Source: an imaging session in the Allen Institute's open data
# A motionless picture sets visual cortex beating at 3.6 Hz

For an hour a mouse looked at stripes that never moved, except to turn through a right angle every nine seconds or so. Its primary visual cortex did not settle. While the animal sat still, the circuit kept dropping out of steady activity into a second or two of rhythmic volleys. Most neurons became much quieter during these bouts, but one in twenty became more active. That minority also answered real changes in the picture especially strongly, and it often fired just before the mouse licked for a change that had not happened.

A slower process ran underneath. Within a few seconds of each change, the neurons that first signalled it handed over to a largely different set.

## The circuit and the experiment

Primary visual cortex (V1) receives the retina's signals through the thalamus and sends a heavy projection back. Its neurons prefer edges of particular orientations and positions. What they make of an input also depends on local inhibition and on how aroused the animal is.

This Allen Institute session followed 3,323 neurons in one adult female mouse. They lay in eight stacked planes, each 400 µm across, from 43 to 311 µm below the surface, and were imaged 10.7 times a second. Excitatory and inhibitory cells alike carried jGCaMP8s, a calcium sensor, here concentrated in the cell body. The two classes cannot be told apart here. Activity is given as the percentage rise in fluorescence over baseline (ΔF/F).

The mouse, head-fixed on a running disc, was at an early stage of learning to detect changes. A striped grating stayed on the screen continuously, and a lick within a second of a change earned water. There were 343 changes among two vertical and two horizontal gratings (taking 0° as vertical, by convention), the members of each pair being 180° rotations of each other. Five minutes of grey screen came before and after, and a short film closed the session.

The mouse knew the rule. In the first 15 minutes it reported 61 of 73 changes (84%), typically in 0.41 s, where chance licking would have scored about 9%. Then, after 0.45 ml of water, it abruptly quit, and reported only 4 of the remaining 244. The other changes came with free water.

All measurements below come from this one session. Results from other work are attributed, and the mechanisms are interpretations.

## 1. The rhythm needs both a pattern and a still animal

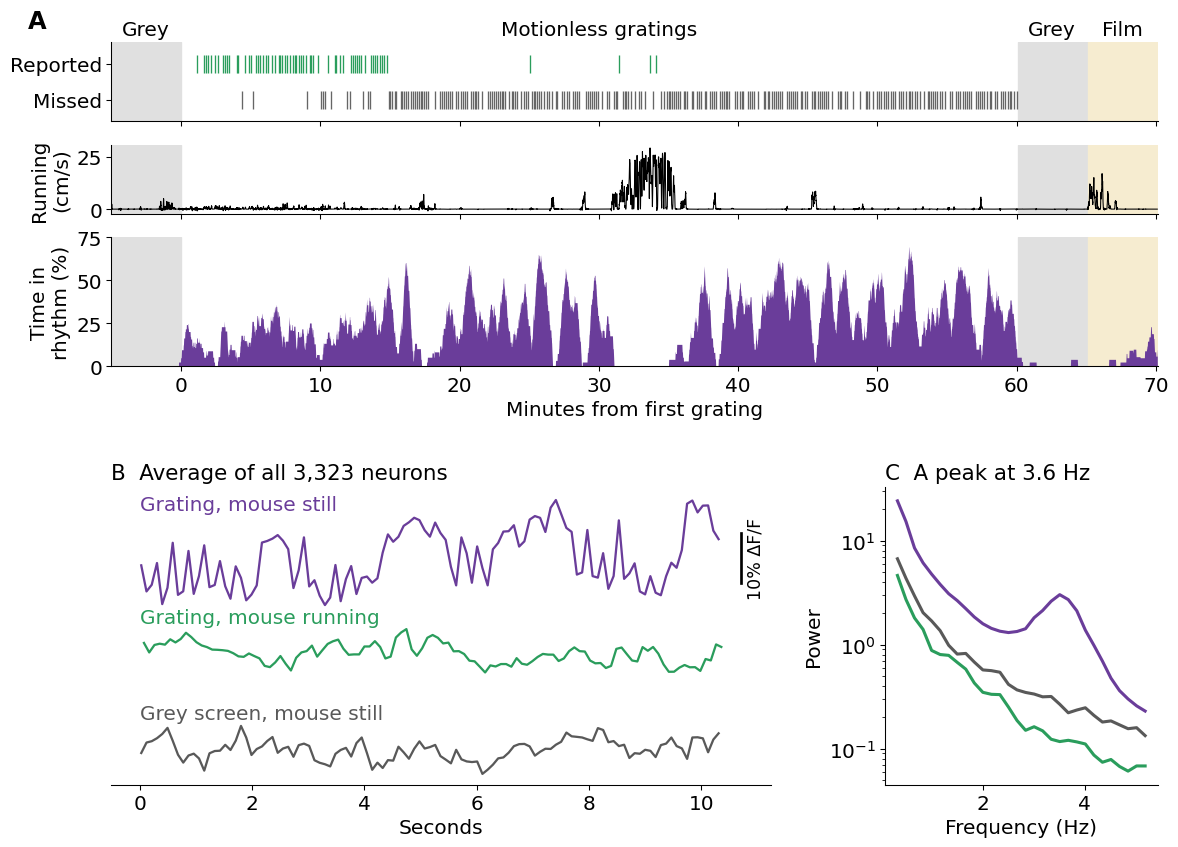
*A: behaviour and rhythm across the session. B: ten-second examples with no change on the screen. C: strength of fluctuations at each frequency, coloured as in B.*

The circuit produced 619 rhythmic bouts during the hour of gratings. A typical bout lasted 1.3 s, or about five cycles, and the longest lasted 5.3 s. The frequency varied little, with half of all bouts falling between 3.4 and 3.8 Hz.

Bouts filled 35% of the time that the mouse sat still before a grating, or about a quarter on a stricter count. They filled under 1% of its still time before a grey screen, where power near 3.6 Hz was ten times lower. Growing drowsiness cannot explain this contrast. The share fell from 36% in the last five minutes of gratings to 1% in the five minutes of grey that followed. The film supported an intermediate 7%.

Arousal seemed to work against the rhythm. Not one bout occurred in 212 s of running, most of it in a single spell. A free drop of water, given after the mouse had quit, cut the share from 37% to 12% for the next 15 s. The pattern mattered too: bouts took up 47% of still time under vertical stripes and 24% under horizontal ones. Part of that gap may reflect the size of the volleys, since larger ones are easier to detect.

Every imaged depth took part. Of all cells, 93% were locked to the cycle, and almost all of those peaked within a sixth of a cycle of the common beat. The swing was about five times larger at 233–271 µm than at 74 µm. Brain movement is an unlikely source, as it should brighten some cells and dim others, and worsen with running. Stray light from surrounding fibres is not the cause either, because 88% of cells stayed locked after that signal was subtracted in full.

A 3–5 Hz rhythm is known from electrical recordings in mouse V1. It can be evoked by visual stimuli (Einstein and colleagues, 2017), and it has been tied to the loop between thalamus and cortex and likened to the human alpha rhythm (Nestvogel and McCormick, 2022). Familiar stimuli evoke a similar oscillation near 5 Hz (Gao, Lim and Chubykin, 2021). Here the bouts kept recurring long after each picture had appeared, so they needed no fresh event on the screen. A plausible account is that steady cortical activity recruits inhibition in the thalamus, whose relay cells then fall silent and rebound in bursts. Arousal would prevent this by keeping those cells depolarised. The thalamus was not recorded.

## 2. Each bout quietens the majority and recruits a small, shallow group

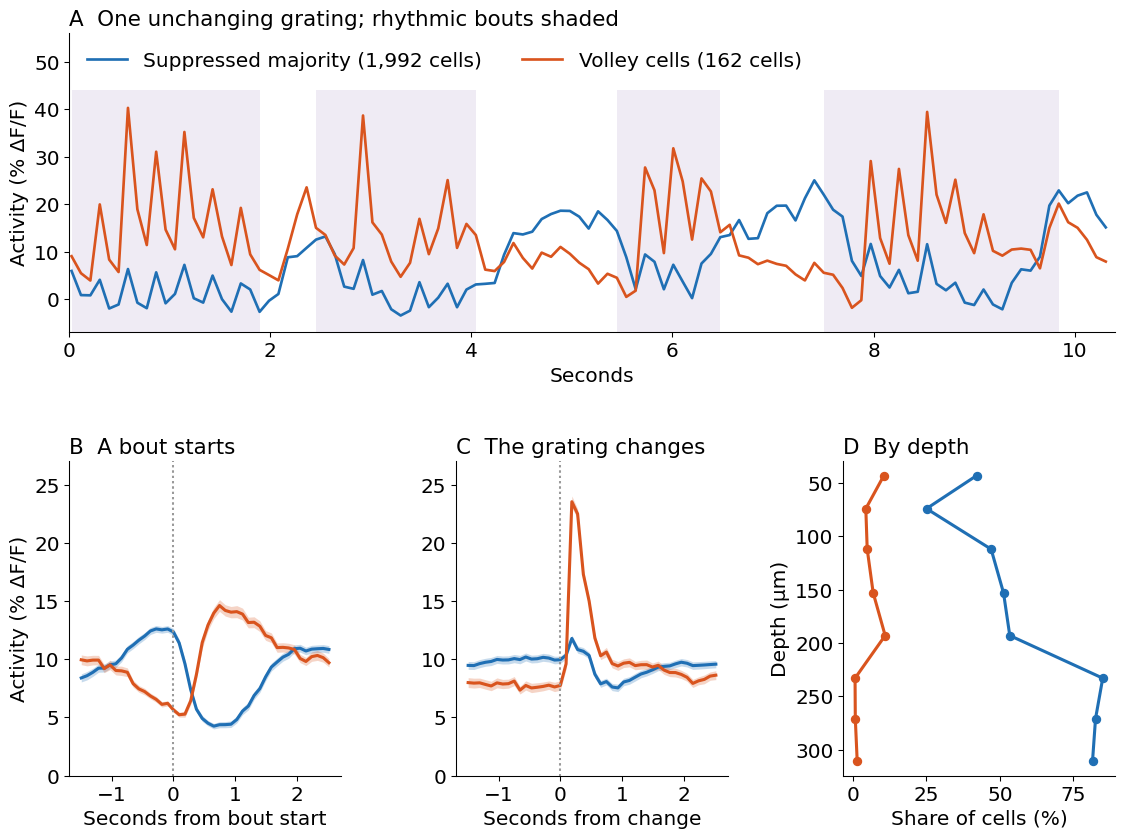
*The two groups during one grating (A), around the start of a bout (B), around a real change (C), and by depth (D).*

Average activity halved during a bout, from 10% to 5% ΔF/F, with the same picture on the screen. In all, 1,992 cells (60%) were reliably suppressed. Another 162 (5%), called volley cells here, did the opposite. On presentations not used to pick the groups, suppressed cells fell from 13% to 4%, while volley cells doubled from 7% to 14%. Of the 162 volley cells, 142 brightened even before any correction for background light.

The two groups peak on the same beat. They differ in which state of the circuit drives them best. As a bout begins the majority collapses, leaving only small pulses, while volley cells fire sharply on successive cycles. The majority's climb beforehand is recovery from the previous bout: after gaps of over 2 s, it held level until the collapse.

The balance changed abruptly with depth. At 193 µm, 11% of cells were volley cells and 53% were suppressed. Just 40 µm deeper, the figures were 0.7% and 85%. The five upper planes held 150 of the 162 volley cells. During bouts those planes kept 61–72% of their usual activity, whereas the three deep planes kept 25–39%. A step this sharp suggests a boundary between layers, although the layers were not identified anatomically.

As a group, volley cells were also unusually sensitive to real changes. They rose by 13% ΔF/F in the first 0.3 s after the grating turned, against 2% for all other cells. Yet they made up only 13% of change-responsive cells. They may prefer sudden, synchronous input and be held down by the inhibition that accompanies steady activity. A pause followed by a volley could then drive them much as a new picture does.

The bouts did not erase the picture. A readout of the population, trained between bouts, named the correct one of four gratings 92% of the time during bouts and 94% of the time outside them. Lingering calcium may help that score, but inferred spiking still gave 82% during bouts.

## 3. Volleys often precede licks at nothing

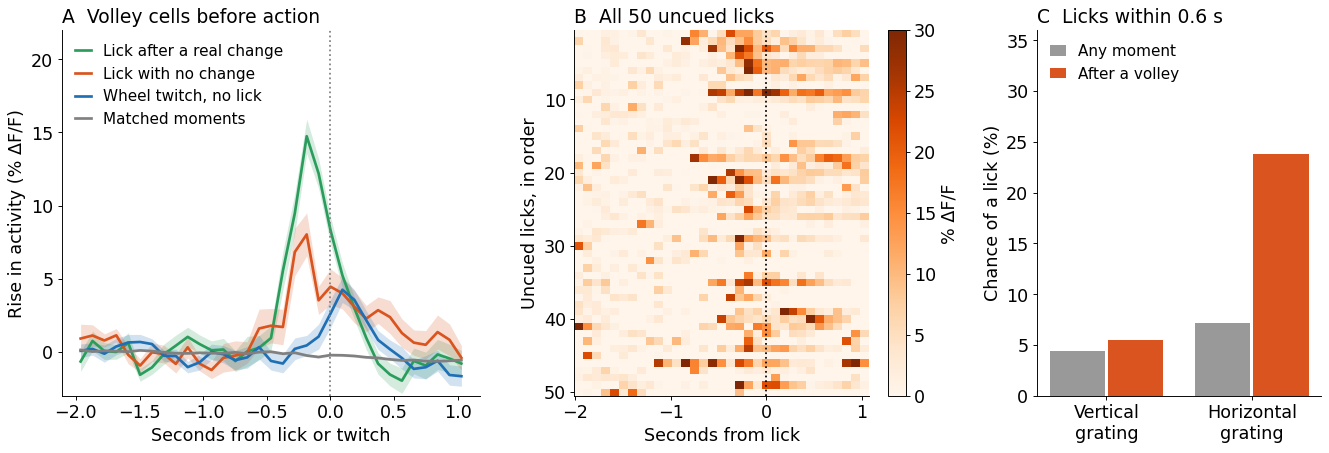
*A: volley cells before licks and wheel movements. B: their activity around each uncued lick. C: the chance of a lick after a large volley, during the first 15 minutes.*

While it was still working, the mouse began licking 50 times after a pause of at least 2 s, and at least 3 s after the last change. Volley cells, identified independently from the later part of the session, rose by 7% ΔF/F some 0.2–0.3 s before these uncued licks. Before correct licks they rose by 12%, with the same timing. At control moments matched for grating, waiting time and recent movement they did not rise at all (p < 0.001).

A large volley came before 23 of the 50 licks, compared with one control moment in ten. A rhythmic bout was under way just before 40% of the licks and about 25% of the controls. Body movement is an unlikely source. The rise was as large before the 32 licks for which the disc had stayed still, and before twitches of the disc without a lick it was under 1%.

The tempting reading is that the brain sometimes mistakes its own volley for a change in the world. Several results limit that reading. V1 kept the two apart: a population readout signalled a change before 63 of 67 cued licks, but only 1 of 50 uncued ones. Only 24 of 172 large volleys (14%) were followed by a lick within 0.6 s, against a background chance of 6%. The link was also confined to horizontal gratings, where the chance rose from 7% to 24%. Under vertical gratings, which produced more of the rhythm, it barely moved, from 4% to 5%. That split was unexpected and rests on few events. Once the mouse had quit, 806 volleys had no detectable effect on licking.

Volleys therefore predicted some false alarms while this mouse was motivated. Whether they cause them is open. A blink or small eye movement could precede both the volley and the lick, and no eye measurements were available.

## 4. The cortex kept seeing the changes that the mouse ignored

A rhythm that halves activity might be expected to blind the animal, and Einstein and colleagues found that it reduces visual responses. Here it did not explain the misses. While working, the mouse caught 15 of 16 changes that arrived during or just after a bout, and 46 of the other 57. Its reaction times were similar, 0.39 and 0.42 s. Later in the session, cells that responded to changes rose by about 28% ΔF/F whether or not a bout had just been under way. A right-angle turn of the whole grating may simply be too strong a stimulus to be masked.

Quitting also left little mark on that response. It slipped from 31% on reported changes to 28% on ignored ones, a drop of about a tenth. A readout trained on the first 15 minutes detected 94% of the changes that the mouse later ignored, with under 1% false detections. The rhythm's share of still time rose from 28% to 36%, and its power doubled over the hour, but gradually.

The largest responses of all, 37%, came on the 16 changes during running. The mouse reported only two of them. The collapse from 84% to 2% success therefore probably arose downstream, perhaps in circuits that decide whether water is worth the effort. The mouse had not lost all interest, since it licked within 4 s of 15 of the 21 later free drops.

## 5. One population signals the change, another the picture that stays

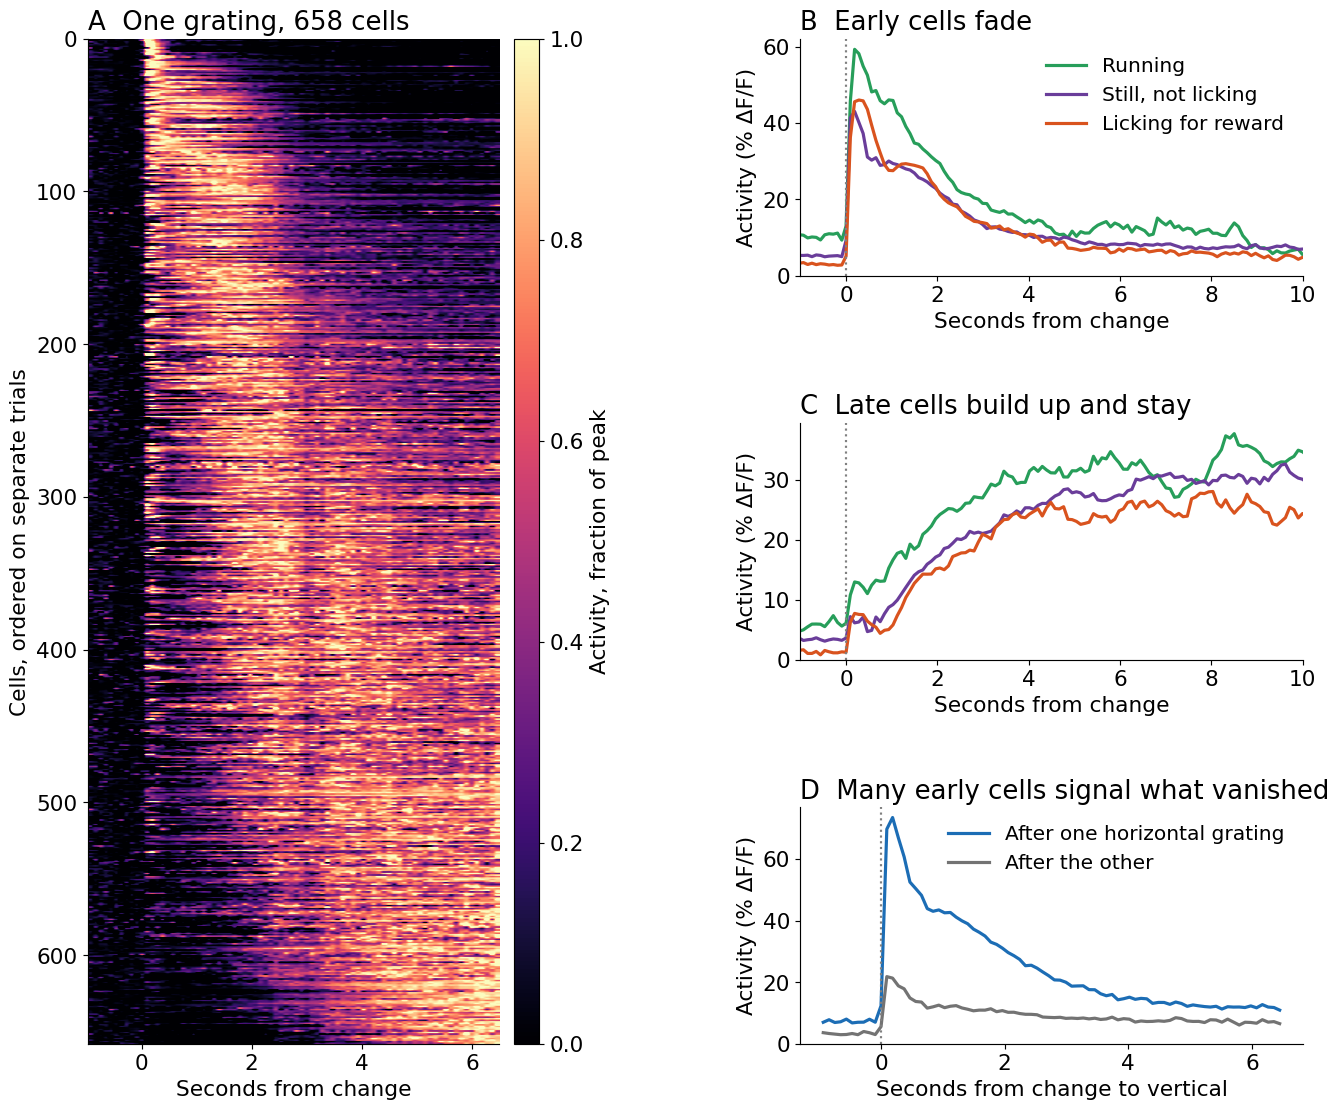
*A: cells driven by one horizontal grating, ordered by timing. B, C: early and late cells for all four gratings. D: early cells sensitive to the previous grating. Cells were chosen on separate trials.*

At least one grating drove 62% of the cells, but at very different times. For 429 early cells (13% of all cells), the response in the first second was more than twice that around five to six seconds. For 970 late cells (29%), the reverse held. Only 38 cells were early for one grating and late for another, so timing seems largely a property of the cell. The two groups are the ends of a continuum.

Early cells peaked within half a second and had lost half their response by 1.7 s. They made up 22–26% of the two deepest planes and a smaller share of the others. Late cells gave a small initial blip, reached half their final level at 1.9 s, and were undiminished at 9–15 s. They grew in this way on 99% of presentations.

The population average concealed the exchange, being 8.6% ΔF/F early and 8.0% late. Yet the early and late patterns of grating preference across cells correlated at only 0.2–0.3, whereas each correlated with itself at about 0.9 on separate trials. Either period identified the grating about 92% of the time. A readout trained on the early pattern and tested on the late one managed 63%, with chance at 25%.

Part of the difference arises because every change also removed a picture. On turns to vertical, about half of the early cells cared which horizontal grating had just vanished, and only a third cared which vertical one had arrived. Over the first second, the most selective averaged 54% ΔF/F after one predecessor and 15% after the other. On turns to horizontal the new picture dominated, mattering to 66% of early cells against 18% for the old. No more than a tenth of late cells depended on the old picture.

The build-up is unlikely to be an expectation of reward, or a product of the rhythm. Its half-time lay between 1.4 and 2.0 s whether the mouse licked for water, sat idle, or ran and had no bouts. Nor is the sensor simply sluggish, because the same cells lost half their signal within about 0.3 s when their grating vanished. Calcium accumulation may stretch the rise somewhat, as inferred spiking reached its halfway point at about 1 s.

Heintz and colleagues (2022) found both fading and growing responses to drifting gratings in mouse V1. They traced the difference to the balance of input from two kinds of inhibitory cell, parvalbumin and somatostatin neurons. A similar release from fading inhibition could produce the late cells here. So could recovery from the previous grating: on the single occasion when a grating followed grey, its late cells answered at once.

## 6. Orientation is stable, but the code for stripe position wanders

Turning a grating through 180° keeps its orientation and presumably shifts its light and dark bars. Many cells noticed. In their sustained activity, 54% distinguished the two horizontal gratings and 32% the two vertical ones.

The population told the horizontal pair apart on all 171 presentations. It told the vertical pair apart on 143 of 164 presentations without running, and on only 3 of 8 with running. Head-fixed mice move their eyes mainly sideways (Meyer, O'Keefe and Poort, 2020), which slides vertical bars across a cell's receptive field while leaving horizontal bars nearly in place. That could explain the gap, though it is untested here.

The cells' preferences within a pair also drifted. Between the first 15 and the last 12 minutes, the pattern separating vertical from horizontal correlated at 0.79. The patterns separating the members of a pair correlated at only 0.42 (horizontal) and 0.29 (vertical). The focal planes moved by less than 3 µm, and losing cells from focus would have degraded the orientation pattern too. Nor can sideways glances explain the horizontal pair's drift. A slow shift in the eye's resting position could, so the drift should not be taken as evidence of learning.

## 7. A few cells stand apart

The two most consistent volley cells in the whole sample both lay in the shallowest plane, at 43 µm, which held only 76 neurons. They were almost silent between bouts, at 1–2% ΔF/F, and rose to 8–11% during them, doing so on nine presentations in ten. A third cell in that plane followed them closely. The three were up to about 220 µm apart, yet their activity correlated at 0.44–0.55. They barely answered real changes. At that depth they may be inhibitory neurons of layer 1, which is known to receive thalamic input. If so, they could help to quieten the cells beneath them. Both the identity and the role are guesses.

About twenty other cells clearly preferred an empty screen. They averaged 33% and 32% ΔF/F in the two grey periods and 4% under gratings, and they shut down within about a second of the first grating. Inhibitory VIP neurons are known to be suppressed by high-contrast gratings (Millman and colleagues, 2020), which makes them candidates.

## What this adds up to

In this mouse, a constant image did not produce a constant state of V1. The last change, and the time since it, decided which tuned cells were active. Stillness allowed their activity to break into volleys. The identity of the picture survived both, and it survived the animal's loss of interest. The most testable suggestion is that the circuit's own volleys engage some of the cells that answer real changes, and that a mouse waiting for a change sometimes acts on them. Tracking the eyes while triggering or blocking volleys from the thalamus would show whether that is so.

